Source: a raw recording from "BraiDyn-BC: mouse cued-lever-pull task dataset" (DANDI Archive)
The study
Water-restricted, head-fixed mice learn over 15 sessions to pull a lever with the right forelimb within 1 s of a tone and hold it for a water drop, while the dorsal cortex is imaged.

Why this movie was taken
It is one of many recordings collected to link cortex-wide activity to behaviour during learning; nobody chose it for what it shows. Awake male VGluT1-Cre::Ai162 mouse VG1-GC#117, training day 5. GCaMP6s in excitatory neurons, seen through the intact skull, reports population calcium, not single cells. Olfactory bulbs at top, visual cortex at bottom, left hemisphere on the left (the picture may be rotated or mirrored). Left panel: blue-excited fluorescence, fixed contrast. Right panel: blue minus violet dF/F, against each pixel's 25th percentile in this clip, -5.7% (black) to +32.7% (white); some blood-flow signal may remain on vessels. 199 frames, 0-59.4 s, about 0.3 s apart, each averaging 9 raw frames, so fast events are blurred. No scale. Tones (0.2 s) at 3.9, 9.4, 19.0, 28.7, 33.3 s (missed) and 44.3 s (successful pull); water at 44.8 s. Lever pulls, with or without licks, also occur outside tone trials; longer pulling bouts at 44.7-48.6, 50.2-53.1 and 55.6-57.2 s.

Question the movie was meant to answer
Does cortical activity change around tones, pulls, licks, water or body movement, and where and when?

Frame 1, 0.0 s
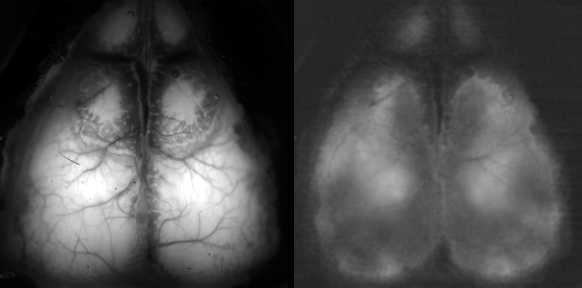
The dorsal cortex of an awake, head-fixed mouse is already active before the first tone, most strongly in paired parasagittal patches midway along the hemispheres, probably limb and trunk somatosensory cortex. Lateral frontal cortex and the posterior edge of visual cortex are also raised, while medial frontal and midline retrosplenial cortex are quieter. The near mirror symmetry fits callosal coupling and shared thalamic or arousal drive. A small posture change, or a movement made before the clip began, could also engage both sides, but no pull or lick is logged here and the load sensor reads only 0.3 of its session average.

The signal comes from glutamatergic neurons. When they fire, calcium enters through voltage-gated channels and binds GCaMP6s, whose slow decay outlasts the spikes. Each pixel pools many cell bodies, dendrites and axons, weighted toward superficial layers. The raw fluorescence, crossed by light-absorbing vessels, mostly reflects indicator level and optical access, so the dF/F carries the activity.

In a trained animal, a tone should reach motor cortex via auditory and association pathways, the right-forelimb pull should engage left motor and somatosensory cortex, and licking should recruit orofacial areas on both sides. By day 5 the tone–pull link is only partly formed (67 of 126 trials were rewarded this session), so the test is whether activity follows the tone, the movement or the reward.

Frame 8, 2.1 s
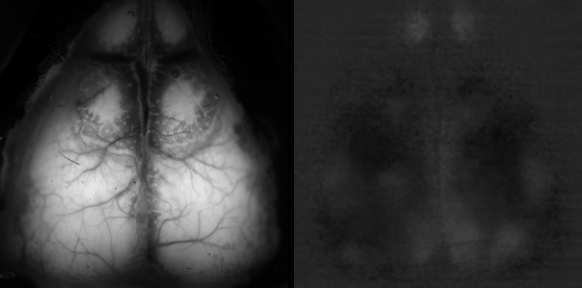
The widespread active state ends within about two seconds, and areas drop out in order, so this is not one uniform calcium decay. Frontal and anterolateral cortex fade first; by 1.2 s medial frontal and lateral cortex lie below their reference level, while the paired parasagittal patches, now compact, and posterior visual cortex remain active. The patches fade last. With no pull or lick logged and a low load-sensor reading, a large movement is unlikely to be ending here; slow GCaMP6s decay from a stronger peak, a small posture change, or a movement made before the clip began could explain their persistence.

At 1.8 s a weak second pattern appears: lateral cortex, probably whisker somatosensory, medial frontal cortex and midline retrosplenial cortex rise on both sides while visual cortex dips. By 2.1 s it has mostly faded. The darkest areas probably reflect less firing, with some residual blood-flow signal possible. The olfactory bulbs stay raised, perhaps through sniffing. With no tone yet and little recorded movement, this shift looks spontaneous, not cue-driven.

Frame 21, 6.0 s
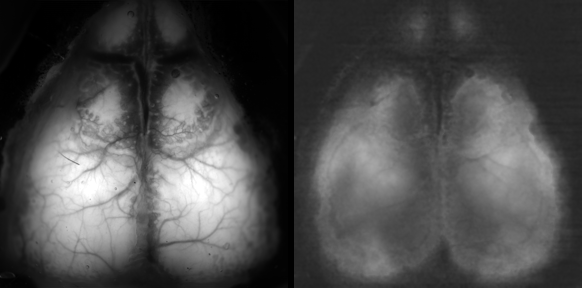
Excitatory cortex passes from a quiet state with brief regional events into a surge across both hemispheres that starts with a lever pull and licking. At 2.7 s frontal and anterolateral cortex fall to their lowest yet while paired posterolateral visual patches rise. By 3.3 s activity has moved to both medial frontal areas and to lateral cortex, more strongly on the right, with left visual cortex lingering. These events precede the 3.9 s tone, and the load sensor is nearly still (0.1 of its session average), so they are probably spontaneous.

After the tone, 4.2 s shows only weak frontal activity, and visual cortex dips by 4.8 s. The surge starts at 5.1 s, together with the pull logged at 5.2–5.9 s and the licks at 5.3–5.8 s. It is too late for a direct auditory response or a rewarded pull; the movement itself, perhaps a late answer to the tone, is the likeliest driver. By 6.0 s it is concentrated in somatosensory, lateral and posterior visual cortex, with both olfactory bulbs raised again. It shows no clear left forelimb bias. The brief midline vessel signal at 5.4 s, just after pull onset, suggests movement-related blood flow or brain motion, but the broad parenchymal rise persists after it fades.

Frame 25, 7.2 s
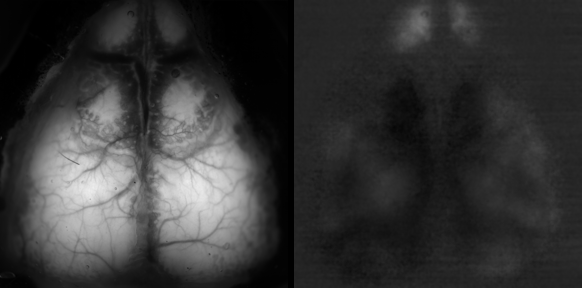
The cortical surge ends abruptly while the olfactory bulbs carry on, so the two are not simply sharing one global drive. Cortex holds its broad somatosensory, lateral and visual pattern through 6.3 s, weakens at 6.6 s, and loses most of its signal by 7.2 s. A fall this fast for GCaMP6s suggests excitatory firing dropped sharply across areas, although delayed blood inflow could deepen the dip if incompletely corrected.

The order resembles the first decline: medial frontal cortex is below reference by 6.9 s, while the parasagittal somatosensory patches, right lateral cortex and posterior visual cortex linger. At 7.2 s faint patches remain. The decline begins about 0.7 s after the pull and licking end at 5.8–5.9 s, which fits the end of a movement episode, with sensory areas outlasting frontal ones.

Both bulbs strengthen as cortex fades, are strongest around 6.6–6.9 s, and remain raised at 7.2 s. Mitral and tufted cells, driven by sniffing or odour, are the likely source, but breathing is not shown. No tone or reward falls here.

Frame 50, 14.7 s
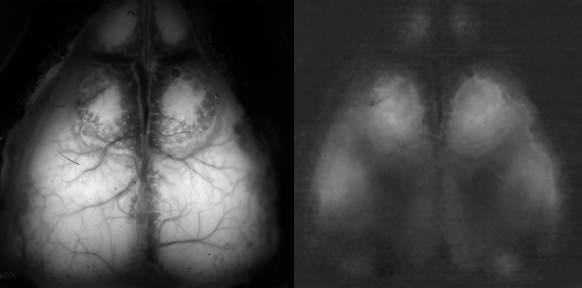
Excitatory cortex falls into a deep trough, then produces separate surges that each accompany a logged lever pull. At 8.4 s most of the cortex is below reference. In the first frames after the 9.4 s tone, frontal and lateral cortex step up to about 3% above reference while visual cortex stays low, but a similar small step at 7.8 s had no tone, so this is too weak to call a tone response.

At 11.1 s, with a pull and licks at 10.9–11.2 s, somatosensory, lateral, frontal and posterior visual cortex rise together; the midline vessels flash at the same moment, as they did with the first pull. The parasagittal patches reach about 17% at 11.7 s and outlast frontal cortex, and by 12.6 s most areas are back near reference. A second pull with licks, at 13.0–13.2 s, brings frontal and lateral cortex up, the left lateral zone most, with the patches joining more weakly by 13.5 s. After another dip at 14.4 s, frontal, probably motor, cortex and lateral cortex rise steeply at 14.7 s as a third pull begins (14.8 s), while the patches stay low.

Pulling therefore recruits overlapping but different mixtures of motor, orofacial and body-sensory cortex, perhaps according to posture and how much licking accompanies it. The near symmetry argues against purely right-forelimb drive. The bulbs are below reference from 8.7 to 10.5 s and recover by 11.7 s.

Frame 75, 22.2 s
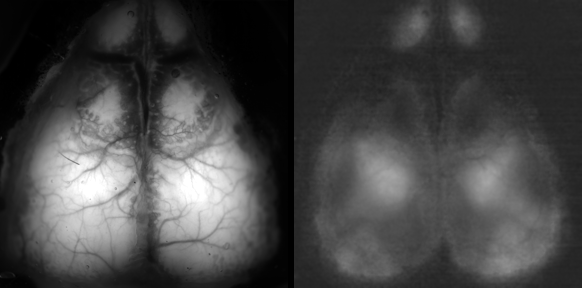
Excitatory cortex fires three steep frontal bursts, then hands over to parasagittal somatosensory cortex. The first, at 15.0 s, exceeds the dF/F scale in both frontal areas during a pull and licks logged at 14.8–15.2 s; by 16.5 s most cortex is below reference. At 18.6 s, before the 19.0 s tone, both anterolateral frontal regions are already raised, and they do not rise further in the first half second after it. At 19.8 s they exceed the scale and activity extends along lateral cortex; by 20.4 s they are near reference while right visual cortex has grown, and at 20.7 s frontal and lateral cortex fire again, 0.9 s after the previous peak.

Neither of these two bursts has a logged pull or lick, and no water falls here. The bilateral site fits orofacial motor and sensory cortex, so an unmeasured jaw or whisker movement, perhaps late after the tone, is possible; an internally generated synchronous discharge is another option.

The parasagittal patches stay dark during both bursts. They rise only once a pull and licks are logged at 21.3–21.8 s, reach about 17% at 22.2 s and then dominate as frontal cortex fades. This handover fits limb or trunk input arriving with the pull. The bulbs, raised at 15.9 s, are below reference at 19.5–21.0 s, mainly on the left, and recover by 22.2 s, perhaps as sniffing changes, though residual blood flow could contribute.

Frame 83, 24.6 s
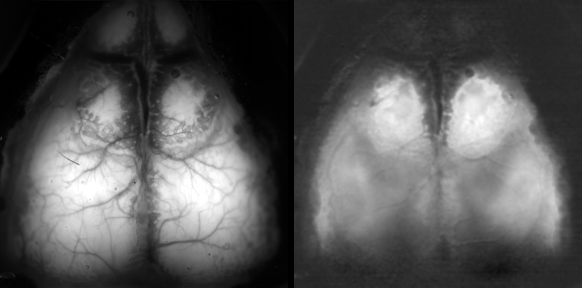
Excitatory cortex shuts down from front to back, passes through about a second of near silence, then ignites frontally on both sides. By 22.5 s frontal cortex is already below reference, while the parasagittal somatosensory patches, posterior visual cortex and bulbs stay active; the patches are faint by 23.1 s, just over a second after the last pull ended. At 23.4 s a small medial frontal and right lateral rise appears as visual cortex dips. It resembles the events at 1.8 and 3.3 s, and may be brief co-activation of linked whisker motor and sensory areas.

After the trough at 23.7 s, frontal and lateral cortex recover by 24.3 s, to about 8% frontally, and frontal cortex is intense at 24.6 s, near 28%. A short pull is logged at 24.7 s, without licks, so the rise starts before the lever moves, as motor preparation would, and peaks with it. The peak resembles the 15.0 s burst, also at a pull, and those at 19.8 and 20.7 s, which had none, so a shared synchronous discharge is also possible. The symmetry does not single out the right forelimb. The last tone was over five seconds earlier and no water falls here. Visual cortex joins little, and the bulbs, already low at 24.0 s, recover slightly at the frontal peak.

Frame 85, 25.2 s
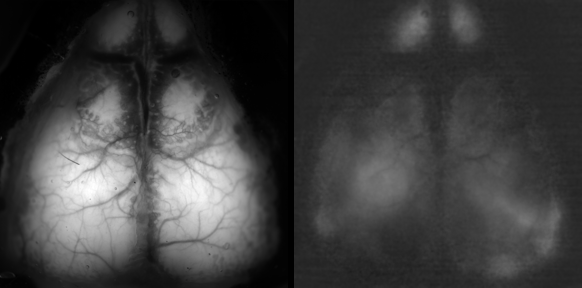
The frontal burst ends almost as abruptly as it began, leaving sensory areas active for longer and the olfactory bulbs rising. Both frontal areas lose about half their signal by 24.9 s and are only slightly above reference by 25.2 s. Excitatory firing must have dropped sharply, but this is fast even for the decay of GCaMP6s, so delayed blood inflow may be deepening the fall.

The left parasagittal somatosensory patch stands out mainly because it fades more slowly than its surroundings, holding about 11% at 25.2 s against 7% on the right. On the right, activity lingers in an oblique band reaching posterolateral cortex. The left lag follows a brief pull at 24.7 s and could carry input from the pulling right forelimb, but a few percent on one short pull is weak evidence. Right posterior visual cortex actually rises from its dip, as do both bulbs. Sniffing resuming after the movement is one possible explanation; no tone or water falls here.

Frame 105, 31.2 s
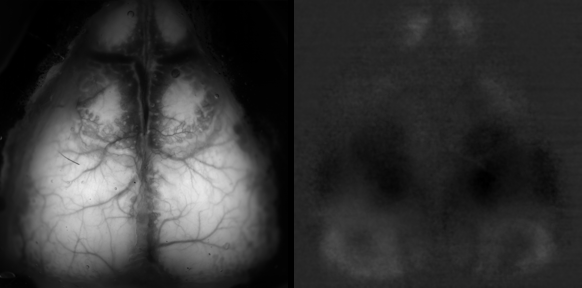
Excitatory cortex drops into a deep trough, then fires two further synchronous bursts in opposite territories while the mouse sits almost still. At 26.1 s nearly everything is below reference except left posterior visual cortex, probably from reduced firing deepened by delayed blood inflow. At 26.7 s frontal and lateral cortex leap in one step to about 22% and 15%, and by 27.3 s they are back near reference with visual cortex below it. No pull, lick, tone or water accompanies this burst.

At 28.2 s, before the 28.7 s tone, medial frontal and posterolateral visual areas are active together while somatosensory cortex between them is low, perhaps a long-range frontal–visual association network. At 29.1 s this has reversed: the parasagittal patches are faintly raised and lateral cortex is low. Lateral cortex shows no auditory-like rise after the tone.

Frontal and left lateral cortex brighten at 30.0 s, and at 30.6 s both visual areas discharge beyond the top of the dF/F scale while frontal cortex stays weak. That is almost two seconds after the tone, with the load sensor at 0.1 of its session average, so neither a sensory tone response nor a body movement explains it. By 31.2 s somatosensory cortex is suppressed, leaving a remnant of the discharge around the rim of visual cortex. The bulbs, low at 29.1 s, have recovered.

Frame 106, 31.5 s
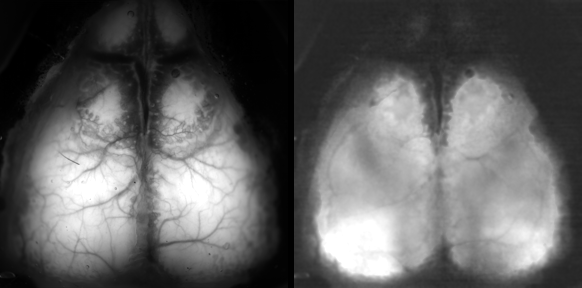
Excitatory cortex switches from near silence to a hemisphere-wide discharge within one 0.3 s step, the most widespread event so far and only 0.9 s after visual cortex last fired. The left visual area again exceeds the top of the dF/F scale, so its true peak is unknown. Its right counterpart, which fired about as strongly at 30.6 s, now rises less, and frontal, retrosplenial and lateral cortex all join. An oblique strip of left somatosensory cortex, within the region suppressed just before, is recruited least.

For GCaMP6s, so steep a rise implies near-synchronous firing of many neurons. The raw fluorescence brightens too, yet the olfactory bulbs do not, arguing against a simple illumination change. The tone was 2.8 s earlier, no water, pull or lick is logged, and the load sensor stays at 0.1 of its session average, so neither the task nor a startle movement is a likely trigger.

Some GCaMP6 transgenic lines show brief interictal-like flashes, bilateral and no closer than about 0.5–1 s, but these are largest in anterolateral cortex and usually weak or absent in visual cortex (PMC5604087). The timing fits; the left visual focus does not, so without electrical recording this remains a guess. A highly synchronous low-arousal state in a still mouse is another possibility.

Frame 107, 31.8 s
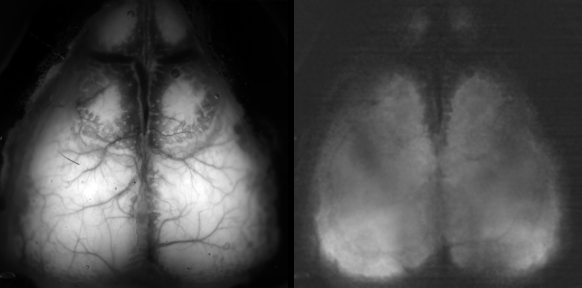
The hemisphere-wide discharge is over almost as soon as it began, and excitatory cortex falls back everywhere at once instead of handing activity from one area to another. Frontal and midline cortex lose half or more of their signal in one 0.3 s step, anterolateral cortex somewhat more, and left visual cortex drops back within the dF/F scale but stays strongest, ahead of its right counterpart. The spared strip of left somatosensory cortex is still the least active.

This largely preserved map suggests one brief synchronous burst followed by calcium clearance, with little new firing. It shares this abrupt rise and fall with the bursts at 19.8, 20.7, 24.6, 26.7 and 30.6 s, and differs from the surges around the pulls at 5.2, 10.9 and 21.3 s, which built and faded over a second or more. Such repetition fits recurrent synchronous discharge better than sustained movement or arousal, and the mouse is still. The fall is quick for GCaMP6s, so uncorrected blood flow may contribute.

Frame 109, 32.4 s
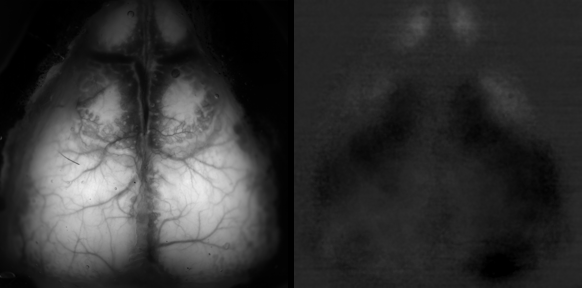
Excitatory cortex finishes the discharge and drops into a trough within 0.6 s, now unevenly. By 32.1 s lateral and much of frontal cortex are at or below reference, while medial parietal, retrosplenial and left visual cortex keep a weak signal. By 32.4 s that is gone too, and an oblique band from medial frontal to lateral cortex is low on both sides. This is too fast for GCaMP6s clearance alone.

The deepest point is right posterior visual cortex, which joined the last discharge less than the left but fired beyond the scale at 30.6 s. The spared left somatosensory strip is also low. The trough therefore does not simply mirror the discharge just before it. Local inhibition or depression left by the earlier burst probably contributes, with delayed blood inflow possibly deepening it.

Anterolateral frontal cortex rises slightly, more on the right, although no lick or pull is logged. The bulbs strengthen slightly. The 33.3 s tone has not yet sounded.

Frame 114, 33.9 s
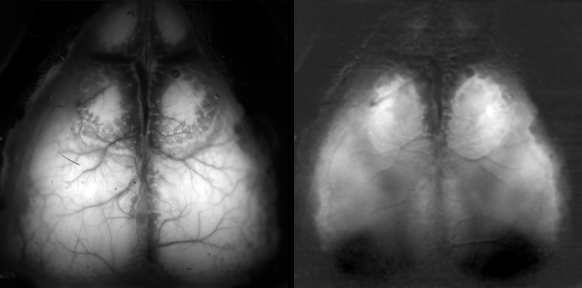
Excitatory cortex fires two brief bilateral bursts in opposite territories, separated by near silence. At 32.7 s both visual areas discharge, strongest along their posterolateral margins, while lateral and much of frontal cortex are below reference. The right visual area, deepest in the trough just before, joins strongly, so its suppression was brief. By 33.0 s visual cortex has lost about a third of its signal as anterolateral frontal cortex rises, and both are faint by 33.3 s. This burst precedes the tone, so it is not cue-driven.

About 0.6 s after the 33.3 s tone, frontal and lateral cortex surge to about 30% and 22% while visual cortex is deeply low. A late orienting response to the tone is possible, but the similar 26.7 s burst had no recent tone, this trial is a miss, no pull or lick is logged, and the load sensor stays at 0.1 of its session average. Counting 30.6 and 31.5 s, successive peaks fall 0.9, 1.2 and 1.2 s apart. This suggests recurrent synchronous discharge with a recovery interval of about a second, its focus alternating between visual and frontal cortex, although four peaks cannot establish a rhythm.

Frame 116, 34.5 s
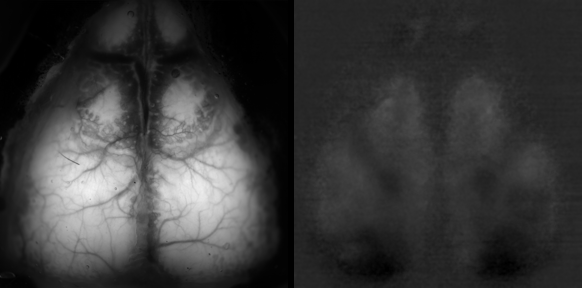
The frontal burst ends within 0.6 s and excitatory cortex settles near reference, without passing activity on to somatosensory cortex. Both frontal areas lose part of their signal by 34.2 s and most of the rest by 34.5 s, leaving faint frontal and lateral activity. The parasagittal somatosensory patches, which joined the burst at about a third of its frontal strength, fall with it and are at reference by 34.5 s. No pull or lick is logged, so there is little limb or trunk movement to drive them. The burst fell largely within the 1 s response window of a missed trial, so strong bilateral frontal activity does not by itself mean a successful pull.

Visual suppression follows its own time course: it deepens on the left at 34.2 s, reaching the bottom of the dF/F scale in much of both visual areas as frontal cortex is already fading, and eases only partly by 34.5 s. Lasting local inhibition or delayed blood inflow could explain this lag. The bulbs stay near reference, without the rebound seen after the 24.6 s burst.

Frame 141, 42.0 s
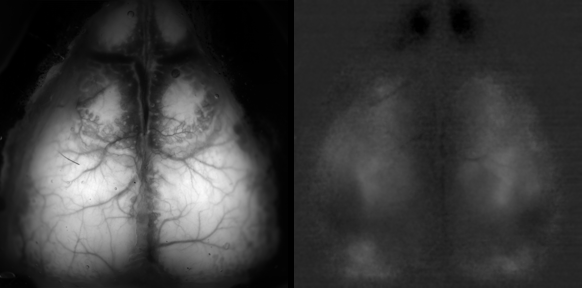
Excitatory cortex turns to sustained somatosensory activity as lever pulling resumes, and the olfactory bulbs rise with it. A pull at 35.1–35.4 s, with a lick at 35.3 s, is the first movement logged for ten seconds. By 35.7 s both parasagittal patches are strongly active while frontal cortex is quiet and visual suppression has lifted.

During the longer pulling bout at 36.6–38.0 s the activity broadens and the patches hold about 20%, with body movement at twice its session average. By 38.4 s it includes posterior visual cortex and an oblique right band reaching posterolateral cortex, while anterolateral frontal cortex stays low and both bulbs are intense. Pulling without licks can therefore engage body-sensory cortex with hardly any frontal activity. Faster breathing during movement could raise the bulbs.

Most cortex is near reference by 39.6 s, with posterior visual cortex lingering. The patches return more weakly around a short pull at 40.3 s, and by 42.0 s frontal and lateral cortex have joined mildly as the bulbs fall well below reference, with no pull or lick logged at that time. The 44.3 s tone is still ahead, so no cue or reward explains these shifts.

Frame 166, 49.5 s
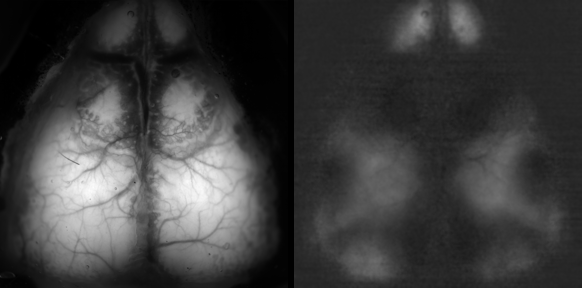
The successful trial recruits a broad bilateral network that narrows to limb and trunk somatosensory cortex while the mouse keeps pulling. Beforehand, activity retreats to lateral and visual cortex at 43.2 s, and frontal cortex is below reference at 44.4 s, just after the tone. Activity starts to rise at 44.7 s, when the pull and licks begin, and by 45.3–45.6 s frontal, lateral and parasagittal somatosensory cortex are strongly active, at about 20%, with a medial frontal zone recruited least. Water comes at 44.8 s, so pull, licking and reward cannot be separated, but the tone alone brings no rise. The bright midline vessel signal from 44.7 s suggests that brain motion or blood flow adds to the peak.

Frontal and lateral cortex fade as licking stops at 46.5 s, while the patches stay strong through 47.1 and 48.3 s, weakening by 49.5 s, after the bout ends at 48.6 s. This fits frontal and lateral drive tied to licking or movement onset, and movement-related sensory feedback in the patches, probably with whole-body bracing, because the slight left bias at 47.1 s does not last. The bulbs rise with frontal cortex here and stay high afterwards; sniffing around the reward, or breathing with movement, is possible.

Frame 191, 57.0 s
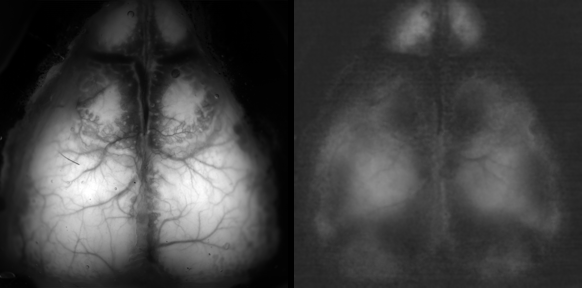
Limb and trunk somatosensory cortex follows the pulling bouts even though no tone or water falls here, so movement alone can account for much of the pattern in the successful trial. Both parasagittal patches strengthen during the first bout (50.7 and 51.9 s) and remain strong at 53.4 s, just after it ends, when the load sensor still reads high (3.6 times its session average over 52–54 s). By 54.6 s, between bouts, the body is quiet and they are faint.

Frontal and lateral cortex rise at 55.2 s, before the second bout is logged at 55.6 s, as preparation would, and at 55.8 s they are active with the patches. By 57.0 s frontal cortex has faded and the patches dominate, repeating the 45.6–48.3 s order. The second bout begins with licks (55.8–56.0 s) and the first has none and no frontal surge, so the frontal part may belong to licking and movement onset and the somatosensory part to sustained feedback. The slight left bias at 57.0 s is weak evidence for right-forelimb drive; bilateral bracing remains likelier.

The bright midline vessels at 51.9 and especially 55.8 s suggest brain motion or blood flow during pulling. The bulbs dip at 54.6 s and recover strongly by 57.0 s, following the body movement, perhaps with faster breathing.

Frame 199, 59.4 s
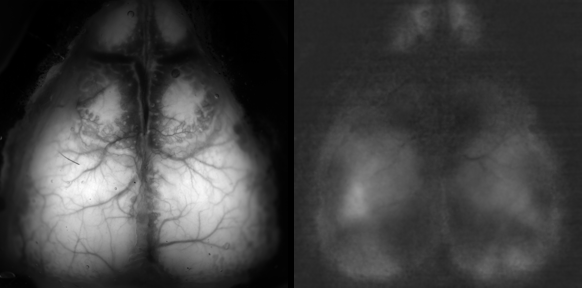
Somatosensory activity outlasts the second pulling bout and becomes one-sided as the mouse keeps moving and pulls again. After the bout ends at 57.2 s, the remaining frontal signal is nearly gone by 57.3 s. By 57.9 s both parasagittal patches extend as oblique bands toward lateral cortex. At the posterolateral end of the left band a compact focus grows from about 10% at 57.3 s to 19% at 59.1 s, then weakens to about 15%. The right band rises less, to about 12% at 58.2 s, and fades while the left still grows.

A further pull is logged at 58.3–58.8 s and body movement is about three times its session average, so the focus is not calcium left over from the earlier bout: it begins before this pull and strengthens through it. It lies just behind and medial to the cortex that responds to right whisker-pad stimulation in this mouse under anaesthesia, so it may be trunk somatosensory, posterior parietal or higher visual cortex, or the edge of the whisker field. Its left position fits the pulling right side, but one event outside the likely forelimb area cannot establish right-forelimb drive.

The bulbs stay strong through 58.5 s and fade by 59.4 s, while the focus is still bright. Posterior visual cortex is also raised at 59.4 s, without a tone or water.

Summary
Excitatory neurons of the dorsal cortex load GCaMP6s with calcium when they fire, so the signal tracks local population activity. Callosal links, thalamic input and arousal probably keep the hemispheres nearly symmetric. Throughout the minute, cortex alternated between quiet troughs and surges whose centre moved among a few recurring territories: parasagittal somatosensory (probably limb and trunk), frontal and lateral (probably motor and orofacial), and visual cortex.

Two kinds of event stood out. Broad surges lasting a second or more accompanied lever pulls, as at 5.2, 10.9, 21.3 and 44.7 s. Brief bursts rose in a frame or two and were nearly gone within 0.6–0.9 s: frontal and lateral at 15.0, 19.8, 20.7, 24.6, 26.7 and 33.9 s, visual at 30.6 and 32.7 s, and hemisphere-wide at 31.5 s. From 35 s pulling dominated, and the parasagittal patches stayed active through most of it. A compact left posterolateral focus was still bright at 59.4 s.

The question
The movie answers this partly. Activity clearly changes around pulls and body movement: the parasagittal patches rose with most logged pulls and followed the load sensor across 2 s bins (rank correlation 0.84). Frontal and lateral cortex rose at 44.7–46.5 and 55.2–56.4 s, around pull onset and licking, but not in the lick-free bouts at 36.6 and 50.2 s, so they may follow licking or movement onset. Tone and water are not needed for either pattern. The left patch sometimes led by a few percent, but no pull showed convincing left dominance.

A tone response is not established: five of six tones were missed, and none was followed within half a second by a clear surge except where the mouse also pulled and licked (44.7 s). Frontal cortex surged at 33.9 s on a missed trial without a logged movement, so it does not by itself signal success. Reward cannot be separated from pull and licking in one successful trial.

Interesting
1. Seven brief bursts (19.8, 20.7, 26.7, 30.6, 31.5, 32.7, 33.9 s) had no logged pull or lick, and the last five fell while the mouse was almost still. The shortest spacing was 0.9 s. They resemble interictal-like flashes known in some GCaMP6 lines, which are also bilateral with at least 0.5–1 s between them, but those are usually weak or absent in visual cortex and were not seen in another Slc17a7 (VGluT1)-driven line (PMC5604087). A synchronous low-arousal state or unmeasured face movement are alternatives. A minute from this mouse the day before had one similarly brief burst, at a pull. Confidence is high that the bursts occurred and low on cause. Cortical electrical recording with pupil and face video would test this.

2. The olfactory bulbs followed body movement (rank correlation 0.67 across 2 s bins) and were uncorrelated with frontal cortex overall (r = -0.08). Mitral and tufted cells may follow breathing, which rises with movement; in locomoting mice bulb oxygenation rises too (PMC6893036), so blood signal must be excluded. Confidence is moderate in the pattern and low in the mechanism. Nasal airflow recording and the separate violet channel would test it.

3. A compact left focus grew from 57.3 to 59.1 s, through a pull at 58.3–58.8 s, while its right counterpart faded. It lies just behind and medial to this mouse's whisker-responsive cortex, so trunk, parietal or higher visual cortex is as likely as barrel cortex. Confidence is high in the asymmetry and low in its identity. Atlas registration with body-part mapping and video would test it.

